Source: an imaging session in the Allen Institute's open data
# VIP interneurons answer a film for one minute, then fall quiet while the mouse runs on

Near the end of this recording, a grey screen gave way to a 30-second film. The VIP interneurons of the mouse's visual cortex responded with their most active half-minute of the session, and cells that had been nearly silent for an hour joined in. Then the film was repeated. By its fourth showing, about nine-tenths of that activity was gone. The mouse was running just as fast, and its pupil was almost as wide.

VIP cells are best known for following running and arousal, and they did that here too. But in a running mouse their activity still spanned roughly a tenfold range, depending on what was on the screen and how long it had been there. Even eight photographs that the mouse had known for weeks held the population at very different levels. In this animal, running appears to make VIP cells more responsive, and vision to decide how much they do.

## The circuit and the experiment

VIP cells are inhibitory neurons, named for the vasoactive intestinal peptide they make, and are concentrated in the upper layers of cortex. Other work has established that they mainly inhibit somatostatin interneurons, which inhibit the dendrites of excitatory pyramidal cells. Active VIP cells therefore tend to release pyramidal cells from inhibition. Somatostatin cells inhibit VIP cells in return, so the pair can tip either way. Only VIP cells were visible here, and everything said below about their partners is inference.

The recording comes from one male mouse, nearly seven months old, in the Allen Institute's Visual Behavior project. Two-photon imaging followed the calcium indicator GCaMP6f about 11 times a second in 61 cell bodies. Of these, 21 lay in primary visual cortex (V1), at depths of 150 and 225 µm. The other 40 lay in the neighbouring lateromedial area (LM), at 75, 150 and 225 µm.

The mouse, free to run on a disc, saw five minutes of grey, an hour of a task, five more minutes of grey, and ten showings of the film. In the task a photograph flashed for a quarter of a second every three-quarters of a second, and licking when it changed earned water. The mouse had met the same eight photographs in 51 earlier sessions. On this day, for the first time in its experience, some flashes were left out, 197 in all.

Activity is given as the percentage by which a cell's fluorescence exceeded its resting level, averaged over cells. Differences between such percentages are called points. The resting level is an estimate, and calcium is a slow and nonlinear report of firing, so the ratios are rough and are not ratios of spike rates.

## The film first excites VIP cells and then suppresses them

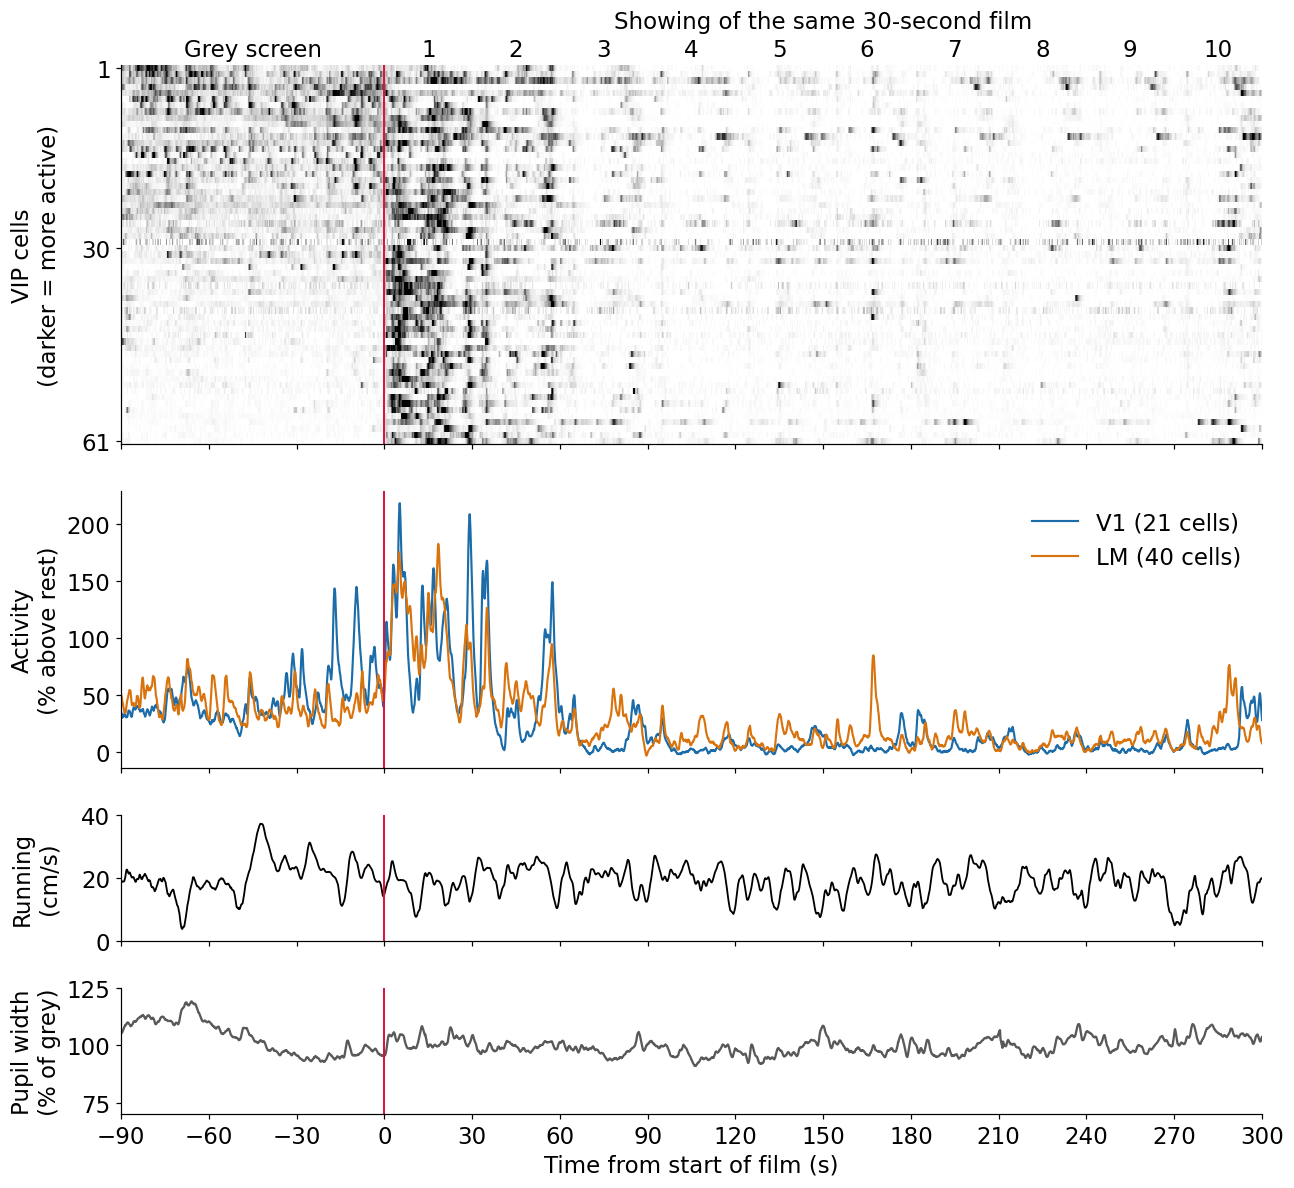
On the grey screen before the film, VIP activity averaged 52%. It was 104% during the first showing, 51% during the second, 19% during the third, and 11% over the remaining seven. The decline had a time constant of about 33 seconds and occurred at every depth in both areas. Sixty of the 61 cells were more active in the first showing than in any later one. The film's effect also changed sign: 51 cells began above their grey-screen level, and from the third showing onward 58 averaged below it.

Running and pupil size do not account for this. The mouse ran at 17 cm/s in the first showing and 18 cm/s in the last seven, and its pupil narrowed by less than 3%. Moments matched for pupil size during running showed the same collapse. Subtracting all the glow from surrounding tissue left it intact. Nor had the cells stopped receiving visual input, because their small remaining responses recurred at the same moments of the film (median correlation 0.64 between alternate late showings, at most 0.27 with the timing shifted).

The end of a long blank did not always bring a surge. When the familiar photographs began after the first grey period, activity over the first ten seconds was only 28%, against 123% over the film's first ten seconds. That was an hour earlier, however, when the pupil was a fifth narrower.

VIP cells are known to be driven by novel photographs and suppressed by familiar ones, from comparisons between sessions (Garrett and colleagues, eLife, 2020). Here a similar reversal took about a minute. One plausible mechanism is that excitation of VIP cells weakens with exposure until somatostatin cells gain the upper hand. That would give pyramidal cells a brief period of disinhibition whenever a new kind of scene arrives. It is a guess that the cells recognised this particular film. No second film was shown, so adaptation to moving scenes in general would look the same, and the mouse may have seen the film on an earlier day. Activity also recovered slightly, to 18%, in the tenth showing, the one in which the pupil was widest.

## Familiar photographs hold the population at different levels

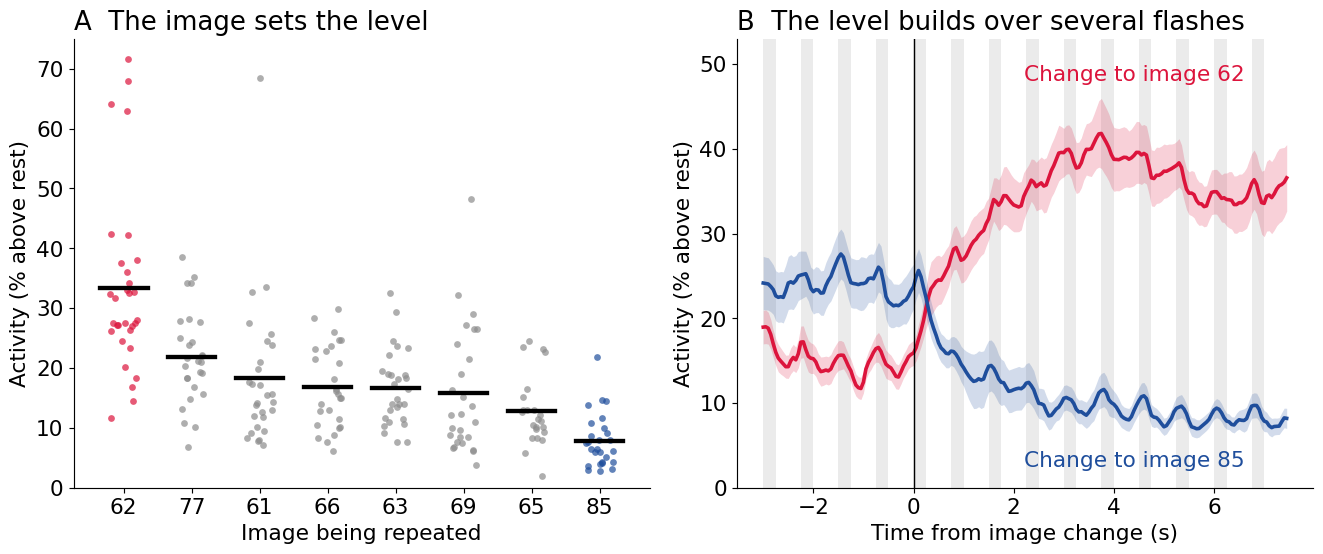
During the task each photograph was typically repeated for about nine seconds. In the left panel, each dot is one such series seen while the mouse was running. One photograph, number 62 in the Allen set, held VIP activity at 33%. Another, number 85, held it at 8%, and the other six lay between 13% and 22%. Across 218 series, the identity of the photograph explained 38% of the variance in population activity. Running speed, pupil size and elapsed time together explained 13%. The mouse ran slightly faster with image 62 than with image 85 (21 against 18 cm/s), but the gap in activity remained at similar speeds, and pupil size and gaze did not differ among photographs.

The cells largely agreed with one another. Activity depended on the photograph in 58 of 61 cells, and 40 were most active with image 62, where an even spread would give about eight. That majority included 14 of the 21 cells in V1 and 26 of the 40 in LM, but only 6 of the 16 deepest cells. The same two photographs came top and bottom in both halves of the hour.

Individual cells had stable preferences of their own on top of the shared one. A cell's profile across the eight photographs correlated between the two halves at a median of 0.75, against 0.46 when it was compared with another cell. Thirty-nine cells kept the same favourite, where the shared bias alone predicts 23.

The population's calcium signal was a sustained level more than a response to each flash. With image 62 it moved only between 32% and 35% over a cycle of flash and gap. After a change to that image it rose from 15% to 40% over five flashes, or about three and a half seconds (right panel). After a change away from it, most of the excess was lost within two flashes. The indicator smooths these time courses, but the cells clearly did not adapt to the first few repeats. Responses that grow over seconds have also been seen in VIP cells during sustained high-contrast stimulation (Heintz and colleagues, Nature Communications, 2022).

Even image 62 left the population below its average on a long grey screen, 47%, although 18 cells exceeded their own grey level. The photographs may therefore differ mainly in how much they suppress. VIP cells are known to favour weak stimuli and to be suppressed by high contrast, while somatostatin cells have the complementary preference (Millman and colleagues, eLife, 2020). Image 62 may simply be poor at recruiting somatostatin cells in this part of the visual field. The pictures were not available to test that idea.

## A missing flash recruits the cells that are active on grey

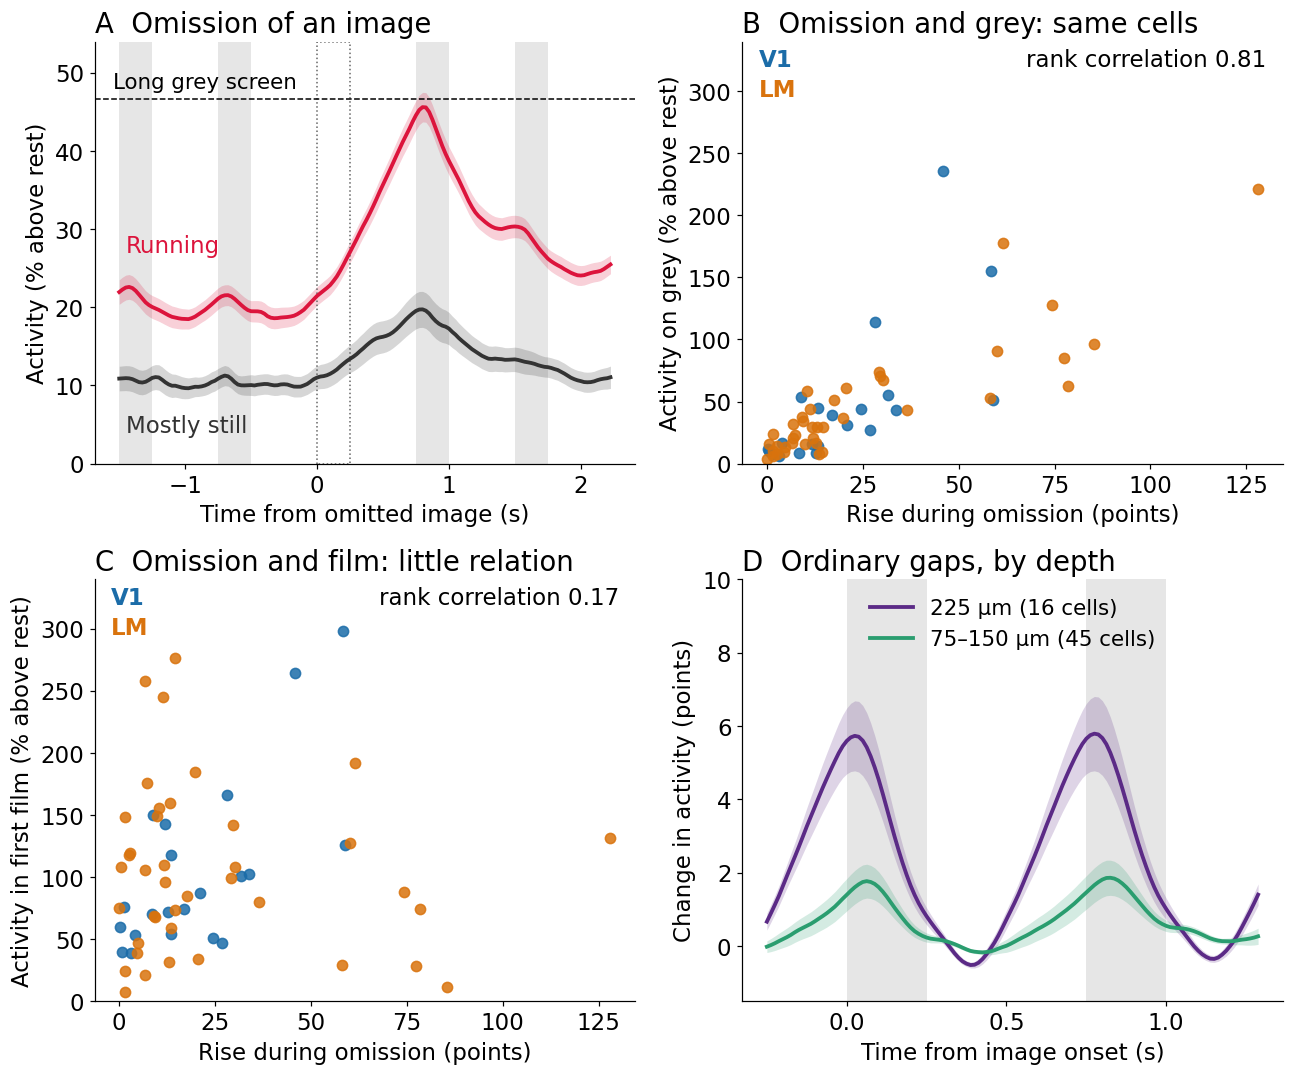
When a flash was omitted, VIP activity climbed until the next one arrived (panel A, where shaded bars are flashes and the dotted bar is the missing one). This is a standard result, and 56 of the 61 cells showed it against shifted timings. It was very unevenly shared, with ten cells supplying half of the total rise.

The climb looks like a return to what the cells do on a blank screen. It was already under way when the missing flash was due, and steepened afterwards. In the running mouse it took the population from 19% to 45%, close to the 47% seen during minutes of grey. The cells that rose most were those most active on grey, with a rank correlation of 0.81 across cells (panel B). Even the grey period before the task, when the mouse had never experienced an omission, predicted which cells would respond (0.62). These were also the liveliest cells during the task as a whole (0.78), so they do not seem to be specialists in blanks.

The omission response said little about a cell's response to the first film (0.17, panel C), although cells ranked consistently between the first two showings (0.81). The 20 cells with the weakest omission responses averaged 8% during running in the task and 16% on grey, but reached 87% in the first film. Six of the ten with the strongest omission responses were less active in that film than on the grey before it, against four of the other 51 cells. Two events that could both be called surprising thus drew on the population in different ways.

The simplest mechanism is release from suppression. Each flash pushes down a set of otherwise active cells, and a longer gap lets them recover further. Electrical recordings in this task likewise found that cortical firing ramps through an omission without a break (Nitzan and Buzsáki, Science Advances, 2025).

Two observations hint that a rebound, or a signal of broken expectation, is added to this release. Activity was still climbing by about 35 points a second when the next flash cut it short, so it would probably have passed the grey level. The rise also depended on the preceding photograph, ranging from 15 to 37 points (p = 0.02), and not in the order of the sustained levels. When the flashes stopped for good, activity did reach 129% before settling near 60%. That single event proves little, because the mouse had just broken into a run and a larger burst arose later on the same grey screen.

## Deeper cells rise together before each flash

In the running mouse, ordinary half-second gaps allowed a small version of the same climb, and it depended on depth (panel D). All 16 cells at 225 µm rose reliably between flashes, against 19 of the 45 shallower cells. The deep cells gained 5.2 points per gap and the shallow cells 1.4. The difference appeared in both V1 and LM, held for all eight photographs, and survived full subtraction of the surrounding glow. When the mouse was still, even the deep cells gained only about one point.

Much of the difference lay in timing. Thirty-seven of the 45 shallow cells did follow the rhythm of the flashes for at least one photograph, and the shallow cells' swings were about two-thirds the size of those at depth. But they peaked at different moments of the cycle and partly cancelled one another, whereas the deep cells nearly always peaked as the next flash arrived.

Both groups rose by 23 points during an omission, but the deep cells were earlier. Among cells with a clear omission response, they reached half their peak about 60 ms sooner, and the deep population also fell back faster after the next flash. Deep VIP cells could thus act together to loosen inhibition just before each image. Different VIP subtypes, or shorter-lived inhibition at depth, could produce this. Faster calcium clearance in the deeper cells could contribute, and only two deep fields were sampled.

## VIP cells were quieter in stillness, and reward did not rouse them

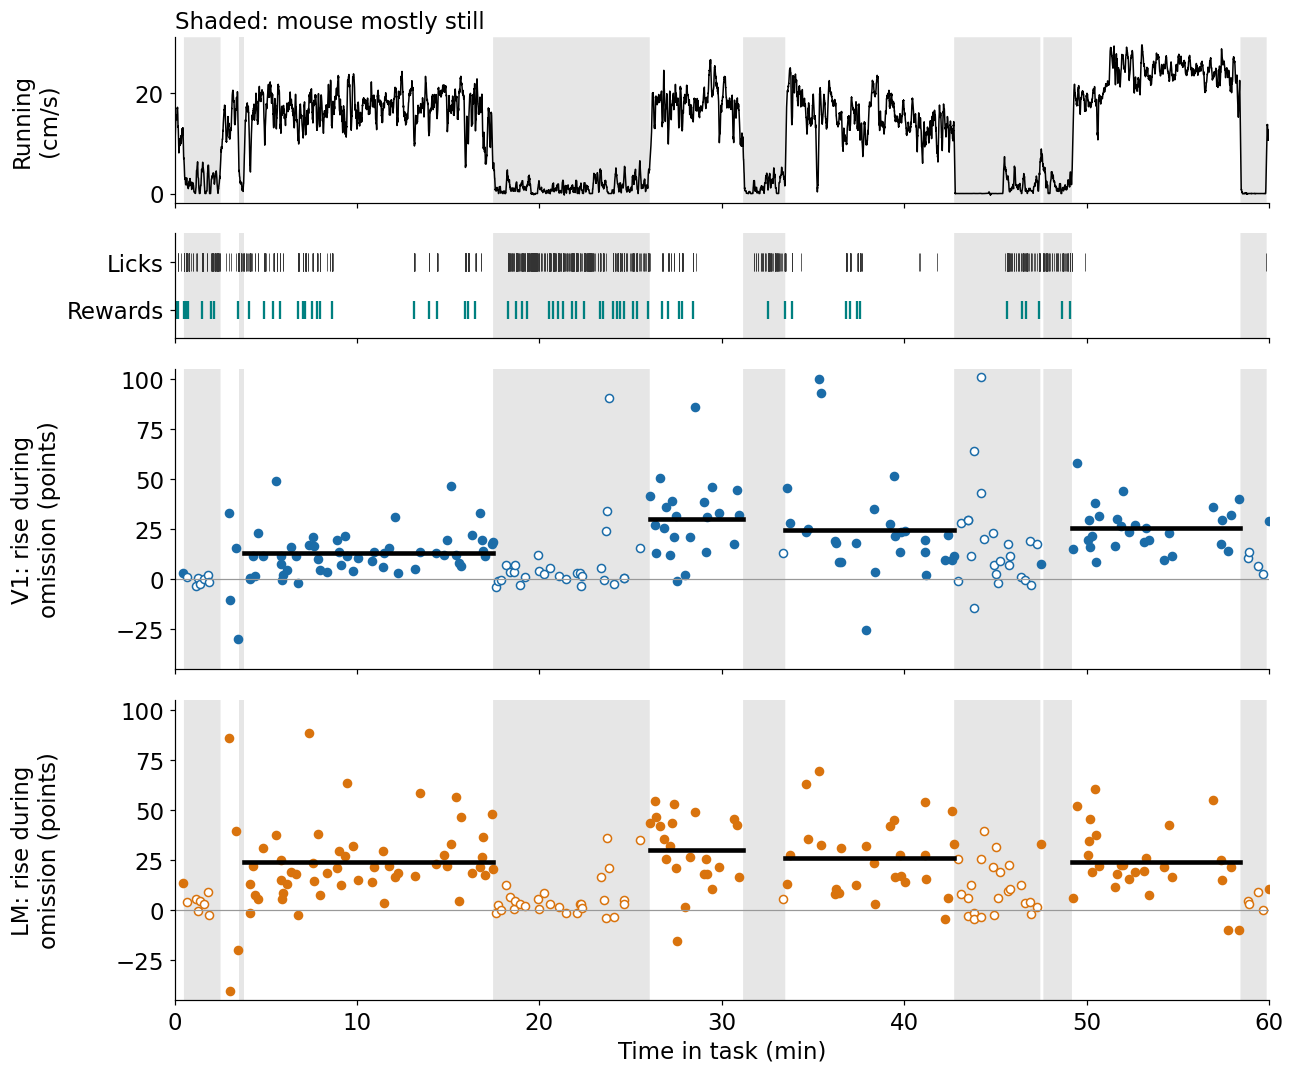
This mouse divided its hour between two ways of behaving. For 65% of the time it ran, licked little and caught only 12% of the image changes. For the rest it stayed mostly still, with a pupil 18% narrower, licked five times as often and caught 43%. It was more willing in that state but not evidently more discerning, because false licks rose from 1% to 11% of unchanged flashes.

VIP activity averaged 20% in the running state and 9% in the still one, where it was low whether or not the mouse was licking. The omission response, shown as one dot per omission in the figure (filled for running, open for still), fell from 23 points to 8. A gap of similar size between the two states remained over a shared range of pupil sizes. The response was smallest, 6 points, when the mouse was still and had licked or was about to lick within 15 seconds. Movement was not strictly required, however: 25 omissions with the disc at a standstill produced a rise of 13 points. In this mouse, a large omission response was no sign of taking part in the task.

Reward did not generally excite the cells either. Around the 64 rewards, 26 cells became reliably less active and two became more active. The fall came from rewards that interrupted a run. When the running mouse caught a change, activity fell from 21% to 9% within three seconds. About half of that follows from stopping to drink, since pauses without licking lowered it from 22% to 15%. The 33 rewards given when the mouse was already still changed little (8% to 6%). This contrasts with the cortex-wide activation of VIP cells by reward reported during early learning of an auditory task (Szadai and colleagues, eLife, 2022). After weeks of training, water may be too predictable to recruit them. The dependence on running fits the known excitation of VIP cells by acetylcholine, which was not measured here.

## Over the hour, V1's omission response caught up with LM's

Because these were the mouse's first omissions, a response to their novelty should have faded. It did the opposite in V1. During running, the omission response averaged 12 points in the first 17 minutes and 26 points from minute 26 onward, and it grew in all 21 cells. The black bars in the figure give its average in each of the four long bouts of running, and show that the growth was complete by the second. LM as a whole barely changed, from 23 to 26 points, although its deepest cells went from 18 to 26. About two-thirds of the growth in V1 remained after allowing for speed, pupil and photograph, and the cells kept their rank order across the hour (correlation 0.84).

This need not be learning about omissions. V1 activity on plain grey also rose from before the task to after it, from 33% to 61%, and the cells that gained most on grey tended to gain most during omissions (0.54). But the mouse was more aroused in the second grey period, running at 21 rather than 14 cm/s with a pupil 19% wider. Nor was the rise on grey peculiar to V1. The deepest LM cells went from 23% to 43%, and LM as a whole stayed level (45% to 48%) only once a slow brightening of its resting fluorescence was discounted.

A general rise in the excitability of VIP cells, partly from arousal, could explain both changes. The focus may also have drifted, since the resting brightness of a typical V1 cell changed by 7%, but omission responses grew both in cells that brightened and in cells that dimmed. The first ten omissions during running gave small and erratic responses overall, so quick learning in the opening minutes also remains possible.

## On a blank screen, each area fluctuates largely by itself

The grey screen was no rest for these cells. The mouse ran through both grey periods, and 56 of the 61 cells were more active then than during running in the task. Their activity rose and fell over seconds, and running, pupil and slow drift explained only about a fifth of that variation.

Much of the fluctuation was local. The LM populations at 75 and 150 µm correlated at 0.63 and 0.56 in the two grey periods, and every pair of depths within an area lay between 0.4 and 0.7. The V1 and LM populations correlated at only 0.33 and 0.23. During running in the task, when both areas received the same sequence of photographs, their correlation rose to 0.58. Individual pairs of cells were only weakly coupled on grey, but pairs that fluctuated together there tended to do so in the task as well (correlation about 0.4 between the two patterns).

A single brain-wide arousal signal would not divide the cells in this way, although with one site in each area the division could reflect distance as much as the border between areas. Shared input from nearby pyramidal cells is one plausible source. Together with the film and the photographs, this suggests that behavioural state sets how active VIP cells can be, while the local visual circuit helps decide when and where they release their neighbours from inhibition.

